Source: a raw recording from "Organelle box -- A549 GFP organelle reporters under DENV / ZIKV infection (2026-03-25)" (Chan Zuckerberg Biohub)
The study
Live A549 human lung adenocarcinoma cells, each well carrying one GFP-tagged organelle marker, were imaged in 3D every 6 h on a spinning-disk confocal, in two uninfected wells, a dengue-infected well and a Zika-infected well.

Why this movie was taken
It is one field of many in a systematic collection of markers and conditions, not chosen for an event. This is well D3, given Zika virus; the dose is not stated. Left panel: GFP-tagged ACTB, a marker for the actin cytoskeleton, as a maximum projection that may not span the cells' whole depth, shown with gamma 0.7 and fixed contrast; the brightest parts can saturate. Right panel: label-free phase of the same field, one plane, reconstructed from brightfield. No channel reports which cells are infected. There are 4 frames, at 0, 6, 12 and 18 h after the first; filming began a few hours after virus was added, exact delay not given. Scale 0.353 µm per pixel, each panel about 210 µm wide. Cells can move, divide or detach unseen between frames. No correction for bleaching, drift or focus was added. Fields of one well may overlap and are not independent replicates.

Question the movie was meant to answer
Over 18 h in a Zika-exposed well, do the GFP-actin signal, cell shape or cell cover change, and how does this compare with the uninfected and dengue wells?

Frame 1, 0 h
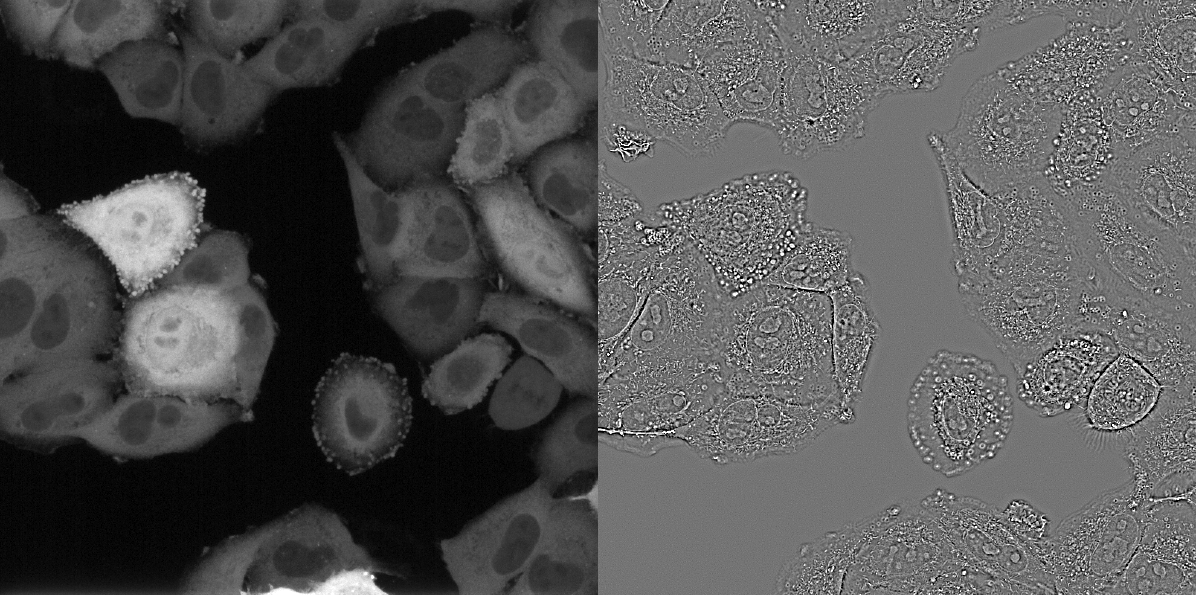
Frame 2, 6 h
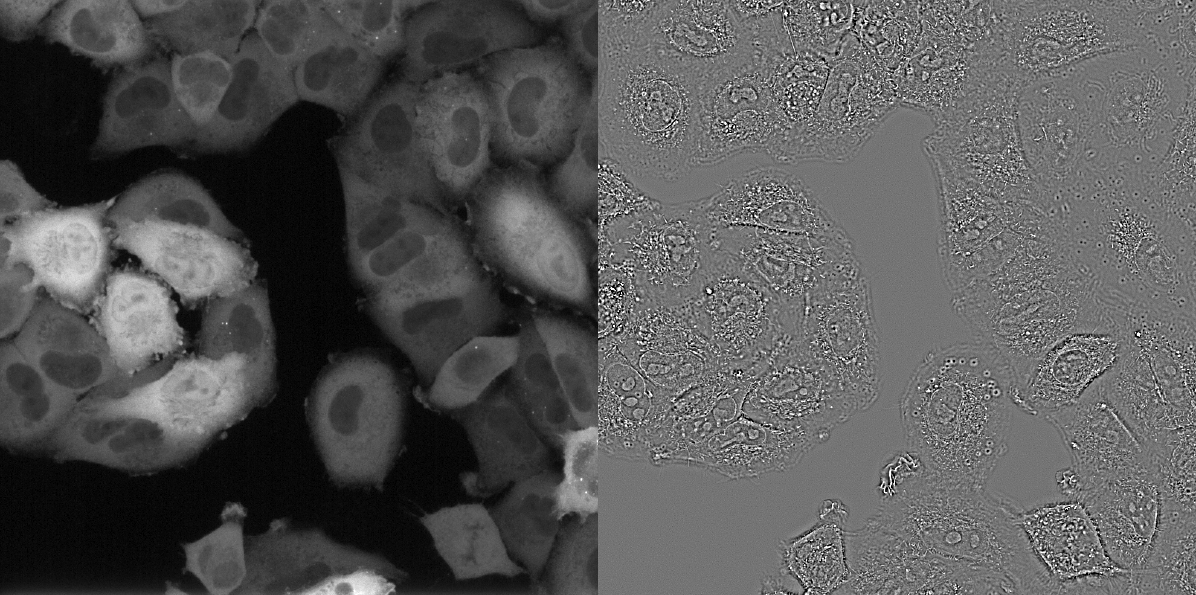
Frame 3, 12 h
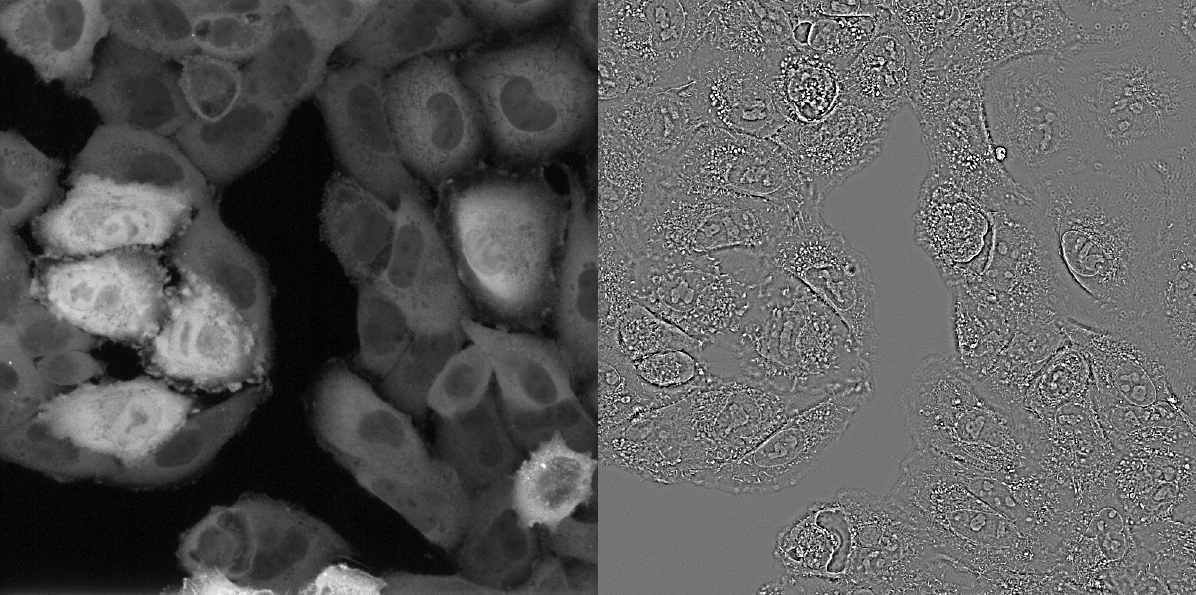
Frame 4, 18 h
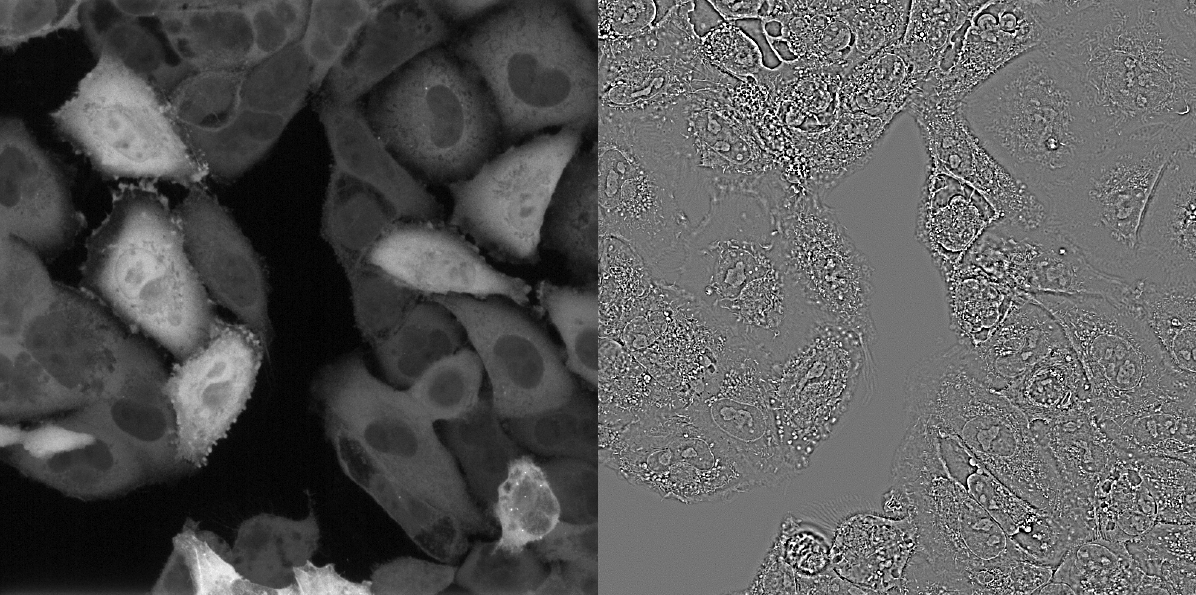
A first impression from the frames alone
A rounded juxtanuclear zone partly excludes GFP-ACTB and sits in the hollow of the nucleus. The bright tag acts as a negative stain. Beside the nucleus, several of these cells have a granular, dimmer zone, sometimes close to nuclear size, and at 18 h the central cell's nucleus curves around it. The earlier notes describe notched nuclei but not what fills the notch. Membrane-packed cytoplasm would exclude cytosolic actin. Known work places Zika replication in remodelled perinuclear ER that can bend the nucleus, so a growing zone would be a label-free hint of infection. A less sharply defined patch is already present at 0 h, probably too early for a large viral compartment, so a Golgi/centrosome region or packed mitochondria is at least as likely. It is unknown whether the zone grows.

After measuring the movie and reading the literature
A dim pocket forms beside some nuclei
In one Zika-exposed field, 2 of 4 scored bright GFP-actin cells at 12 h and 2 of 3 at 18 h have a smooth-edged dim oval in a hollow of the nucleus; it resembles the known Zika replication compartment, but infection was not tested and these few cells may be siblings.

Nothing here shows which cells are infected, and no ER, Golgi or centrosome marker, single plane or matched uninfected bright cell was available. The cause of the finding is therefore untested.

What is seen: in the left island, unusually bright GFP-actin also fills the nucleus, so other structures appear by exclusion. Nucleoli are dark, and so is a patch outside the nuclear rim. Two appearances were grouped by the first reader. At 0 and 6 h the patch is granular and shallow. In 2 of 4 scored cells at 12 h and 2 of 3 at 18 h it is a deep oval in a hollow of the nucleus. These are 4 cell-frames, perhaps of only 2-4 related cells, and cells cannot be followed with certainty across 6 h. The right-hand bright cell has none.

The deficit is 0.22-0.26 at 0 h, 0.13-0.26 at 6 h, 0.36-0.42 in the sharp late cells and 0.15-0.22 in the other late cells. Relative to nucleoli, the sharp zones score 1.22-2.06 and all nine others 0.46-0.97. Several measures weaken this. Nucleolar contrast is lower in the sharp cells, inflating the ratio; with a whole-cell reference one sharp zone (0.81) barely differs from 0 h (0.85); edge gradient and phase texture do not distinguish the zone reliably. Smoothness and nuclear curvature are visual judgements. Growth in area is not shown, and 26-56 um2 cores do not support 'close to nuclear size'.

Maximum projection could have hidden or exposed a zone as cells changed thickness, mimicking deepening, though it is unlikely to create an oval fitted to the nucleus. Saturation is negligible.

Controls cut both ways. Diffuse patches occur in 2 of 3 uninfected fields (0.23, 0.29), and the one hand-picked cell in another Zika field reaches only 0.35. No sharp oval was seen in three uninfected fields or one dengue field, but they contain no comparable bright cells. An automated measure of ordinary nuclei had more dim hollows in the main field, yet inspected late cases were mostly segmentation errors.

The sharp form fits known biology: Zika gathers ER beside a concave nucleus (PMC8699624), and clusters replication vesicles on one side of the nucleus in A549 (PMC13288479). I give a viral compartment about 50%, normal Golgi/centrosome 30%, clone or stress 15%, optics 5%. The early diffuse patch is probably ordinary. All that may be new is the negative-stain readout. Single-plane stacks with dsRNA, ER and Golgi stains, in matched infected and uninfected bright cells, would decide.

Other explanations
A. Normal Golgi/centrosome or mitochondria-rich region in a naturally notched nucleus, about 30%. For: diffuse patches in 2 of 3 uninfected fields; notched nuclei in uninfected wells. Against: the hollow of ordinary uninfected nuclei is usually as bright as the surrounding cytoplasm (late: median ratio 0.96; 4 of 71 below 0.85), and no sharp oval was seen there. That measure cannot segment the bright cells holding the known positives, so this is not a validated negative.
B. Peculiarity, stress or non-viral aggresome of one abnormal bright clone, about 15%. For: all four scored sharp cases come from one island. Against: the bright cell on the right lacks it (possibly different origin); one ordinary ZIKV_5 cell has a second dim zone.
C. Projection, thickness or focus effect, about 5%. A maximum projection can hide or distort a zone, because bright cytoplasm above or below fills it; cell flattening between frames could expose an unchanged zone and so mimic deepening. It is less likely to create a dark oval with the nucleus bent round it. Nucleoli, as internal control, did not darken in step, but they lie at another position and depth. Reduced image size and the fixed display do not explain it; intensities were linearised for gamma; saturation is negligible.

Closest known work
Nearest: PMC8699624 (opened, passages). In SNB19 cells Zika gathers ER into one compartment beside the nucleus, mature in 23% of infected cells at 12 h and 79% at 24 h, with the nucleus typically distorted into a concave bean shape. Same geometry and timing; differs in cell line, fixed cells and positive stains. Text and legend suggest its Figure 1 shows this arrangement; not viewed.
PMC13288479 (opened, passages): about 80% of Zika-infected A549 cells have one-sided replication vesicles at 24 h. Same cell line; direct viral stain.
PMC10754076 (opened, passages): perinuclear main compartments of 50-300 um2, live ER imaging; positive ER marker.
PMC7708840 (opened, passages): dense crescent of ER with dsRNA in Zika-infected cells.
PMC5915449 (opened, passages): Zika factories along the nuclear edge in Vero cells from 12 h; none obvious with dengue.
PMC10766649 (opened, passages): F-actin moves to the perinuclear region in Zika infection, in tension with a GFP-actin-poor zone, though this tag is mostly diffuse here.
PMC13517270 (opened, passages): NS3 alone builds a similar compartment.
Left as new: only the exclusion of a GFP-actin background as a possible live readout.

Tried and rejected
Mean-subtracted nuclear segmentation found nothing and was dropped. The multi-threshold version works on dark nuclei only, and picks up gaps and fused neighbours. Hollows below 0.85 of the ring: main field 0/10 at 0 h, 4/11 at 6 h, 5/21 late; ZIKV_5 0/4, 1/3, 1/7; dengue 2/12, 1/12, 3/35; uninfected 4/24, 1/21, 4/71. The main-field excess is not used as evidence: four of its five late flagged cases were inspected and gave rounded or overlapping cells, gaps or an ambiguous edge, not clear zones; the 6 h cases were not inspected. Half-depth area leaked for diffuse zones. Edge gradient and phase texture amplitude did not separate sharp zones reliably.

